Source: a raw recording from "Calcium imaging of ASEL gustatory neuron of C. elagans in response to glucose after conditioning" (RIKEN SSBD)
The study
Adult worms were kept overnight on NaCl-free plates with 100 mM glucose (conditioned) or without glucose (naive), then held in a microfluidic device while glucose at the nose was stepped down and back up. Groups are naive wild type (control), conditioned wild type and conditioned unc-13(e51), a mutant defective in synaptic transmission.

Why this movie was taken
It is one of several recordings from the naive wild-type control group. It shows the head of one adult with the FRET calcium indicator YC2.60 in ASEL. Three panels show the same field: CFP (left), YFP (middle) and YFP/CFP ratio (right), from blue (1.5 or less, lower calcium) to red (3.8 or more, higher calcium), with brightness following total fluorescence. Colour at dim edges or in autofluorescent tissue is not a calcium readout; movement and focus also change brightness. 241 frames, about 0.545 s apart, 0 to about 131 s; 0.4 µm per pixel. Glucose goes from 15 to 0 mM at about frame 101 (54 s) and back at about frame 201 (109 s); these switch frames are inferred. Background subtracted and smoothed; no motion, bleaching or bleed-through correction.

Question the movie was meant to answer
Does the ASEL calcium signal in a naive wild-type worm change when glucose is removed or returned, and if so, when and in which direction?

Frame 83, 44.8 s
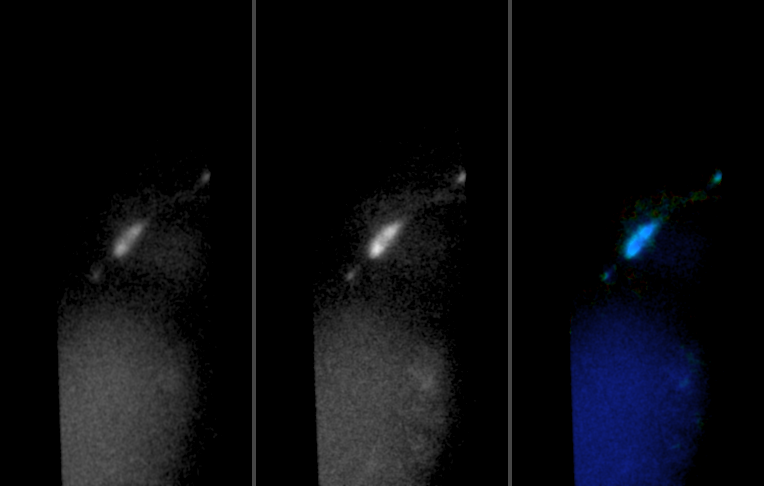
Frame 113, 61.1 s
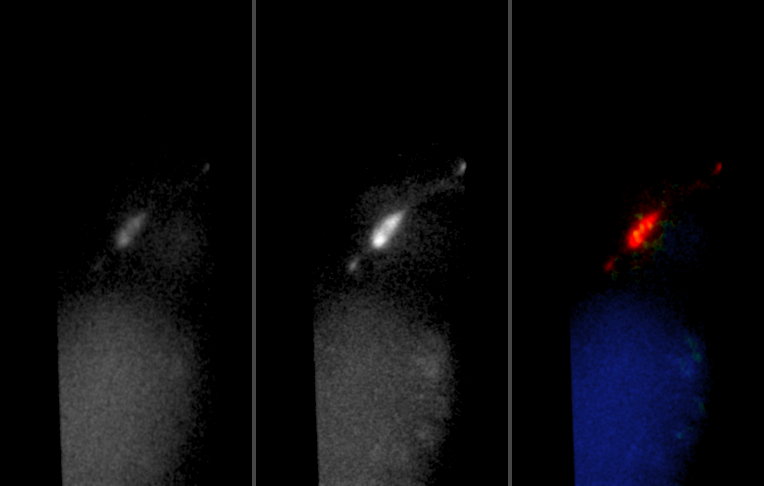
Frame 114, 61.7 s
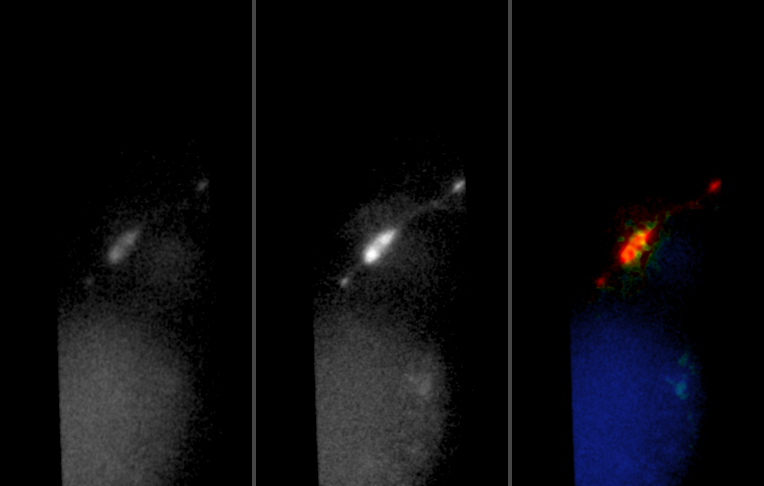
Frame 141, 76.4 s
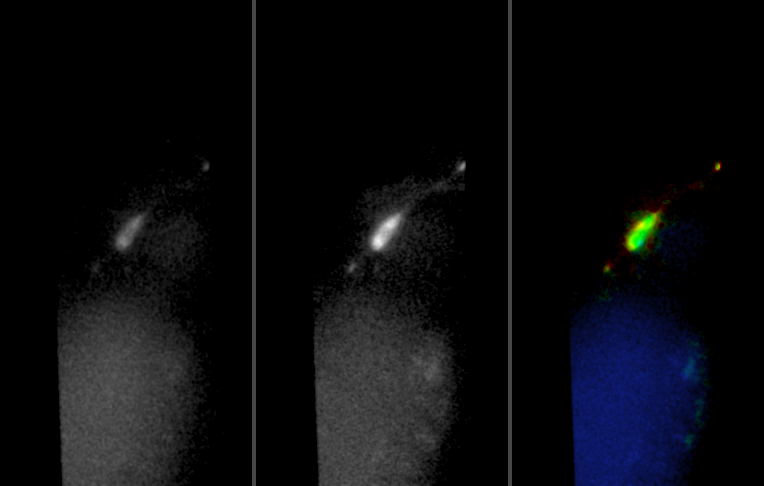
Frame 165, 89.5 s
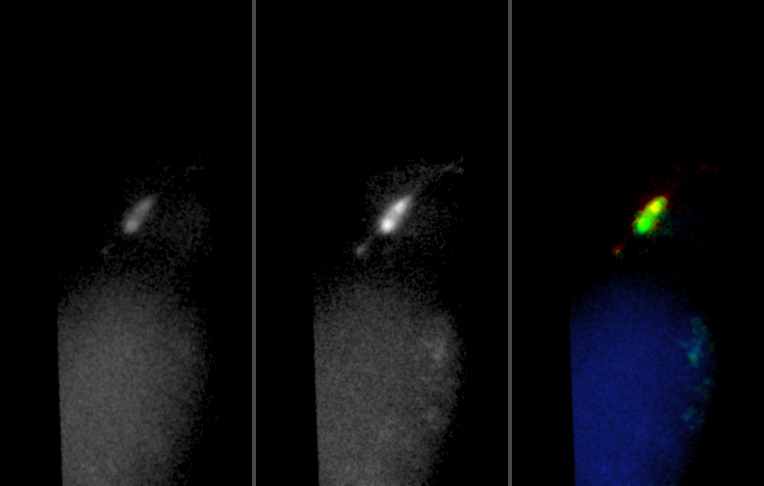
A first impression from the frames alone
ASEL, known mainly as an ON cell for salt, fires an abrupt two-phase OFF response to glucose removal. Seen: the soma ratio is 1.9 at 54.6 s, 2.35 at 55.1 s and 3.1 at 55.7 s. It then climbs more slowly to about 3.9 near 60 s and decays to about 2.7 by 74 s. CFP dims while YFP brightens, and the interior of the autofluorescent tissue does not follow. Established: in other work ASEL is excited mainly by rising NaCl, so activation by a falling solute has the opposite sign. Inference: the fast first second may be regenerative calcium entry (for example EGL-19), and the slower seconds may be accumulation or continued sensory drive. Alternatively, glucose could tonically hold the cell down, so that removal releases it. Removing 15 mM solute also lowers osmolarity. The direction may well be the effect the study was designed to find. The two-phase shape is the less expected part.

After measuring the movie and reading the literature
Taste neuron switches on when glucose leaves
When glucose is removed at the nose of this worm, its left salt-taste neuron gains calcium within about two seconds, as the source paper already reports, while the suspected two-step shape of that rise is undecided at this frame rate.

What cannot be decided comes first: whether the rise has two phases. In WT_12 the ratio is fitted equally well by one or two exponentials (AICc gain -0.1), and the CFP fraction, unclipped pixels and CFP alone prefer one. Against that, so small a deficit arises in only about 4% of simulated one-phase rises, so the ratio leans mildly to two. The test is weak: it identifies a true two-phase rise in only 28-33% of simulations. None of the 5 responding worms favours two phases.

The rise itself is real. In WT_12 the soma ratio goes from 1.88 to 3.11 by frame 103 and 3.91 at frame 112, then decays to 2.71 by frame 137. YFP rises and CFP falls, which focus or motion would not give, and autofluorescent tissue does not follow. No other moment of the movie rises as fast (0 of 218 windows). YFP clips slightly at the peak, but pixels that never clip show the same rise. Spatial smoothing and background subtraction could not produce it.

Repetition is good but not uniform. The rise is clear in 3 of 4 naive worms. WT_13 is ambiguous, because it was already rising. The single unc-13 worm rises, starting slightly before the inferred switch. The single conditioned wild type shows no locked rise. The fall on glucose return exceeds the previous trend in 3 of 4 naive worms and in unc-13.

Seen: a calcium increase at the inferred removal. Inferred: that glucose loss is the trigger, because switch frames are inferred and no mock switch exists. Untested: EGL-19, release from tonic inhibition, and osmotic controls. The Methods state that buffer was adjusted to 350 mOsm with glycerol, which weakens the osmotic rival.

The direction is already published. PMC10503759, very probably the source, says in its abstract that ASEL activity increases when glucose decreases, shows it in naive and conditioned wild type and unc-13, and notes that ASEL responds to increases in ions. All-or-none, EGL-19-dependent depolarisation of this neuron is known for NaCl (PMC6401061), but as voltage and for the opposite sign of step. What is left as new is an undecided onset shape, needing faster imaging, graded glucose steps, a logged valve and egl-19 reduction of function.

Verdict: an accurate observation of the paper's main imaging result, with a two-phase reading the movie can neither establish nor exclude.

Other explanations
1) Two true phases (regenerative EGL-19 entry, then accumulation): about 0.2. For: WT_12 reaches 62% of peak in two frames and then climbs for about 5 s; its ratio fit is unusual for one phase (about 4% of simulations); all-or-none EGL-19 depolarisation by NaCl is published for this cell (PMC6401061). Against: 0 of 5 responders favour two phases; CFP alone prefers one; amplitudes vary from 22% to 107%, although expression, baseline and saturation also affect them. Untested: egl-19, graded steps, faster imaging. I no longer use WT_7's early plateau alone as evidence, since its YFP clips; its unclipped pixels also plateau early.
2) Osmotic drop: about 0.05. Buffer stated as adjusted to 350 mOsm with glycerol; not tested here.
3) Valve or pressure: about 0.05. The opposite switch gives a fall, but no mock switch exists.
4) Motion, focus, clipping or processing: below 0.02 for the rise.
5) Spontaneous activity: below 0.03 for WT_12, WT_6 and WT_7; not excluded for WT_13, and less firmly for unc-13.
6) Input from other neurons: low; 1 of 1 unc-13 rises, and the paper notes peptides are not excluded.

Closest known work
PMC10503759, opened in part: very probably the source; same OFF response, and it notes that ASEL responds to increases in ions. Left as new: only the onset shape, which is undecided.
PMC6401061, opened in part: all-or-none, EGL-19-dependent depolarisation of ASEL by NaCl up-steps. Same cell; differs in stimulus, sign and readout (voltage).
PMC8429449 and PMC6333676, search openings only: ASE and NaCl, not glucose.

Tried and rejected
Corrections to my first draft: (a) some double-exponential fits in a check had not converged (WT_13 and unc-13 had a worse residual than the simpler nested model), so the AICc gaps of 9-20 are withdrawn; refitted with many starts in checks (unc-13 and WT_13 were still imperfect; a check seeds the double fit from the single one). (b) Clipping was called negligible over the whole movie, but it is concentrated at the peaks; repeated with pixels that never clip. (c) WT_13 is now ambiguous and not counted as a clear responder or as a fall on return.
Other checks: ring background, fixed discs, CFP fraction, CFP alone, simulated power; repeated frames (none). An apparent dendrite lead (2.45 against 1.94 at frame 101) is rejected: dim CFP and no background subtraction.
Processing: spatial smoothing and background subtraction are not temporal averaging and could not create a time-locked rise with opposite channel changes; sampling every 0.545 s could create or hide an apparent two-step shape.

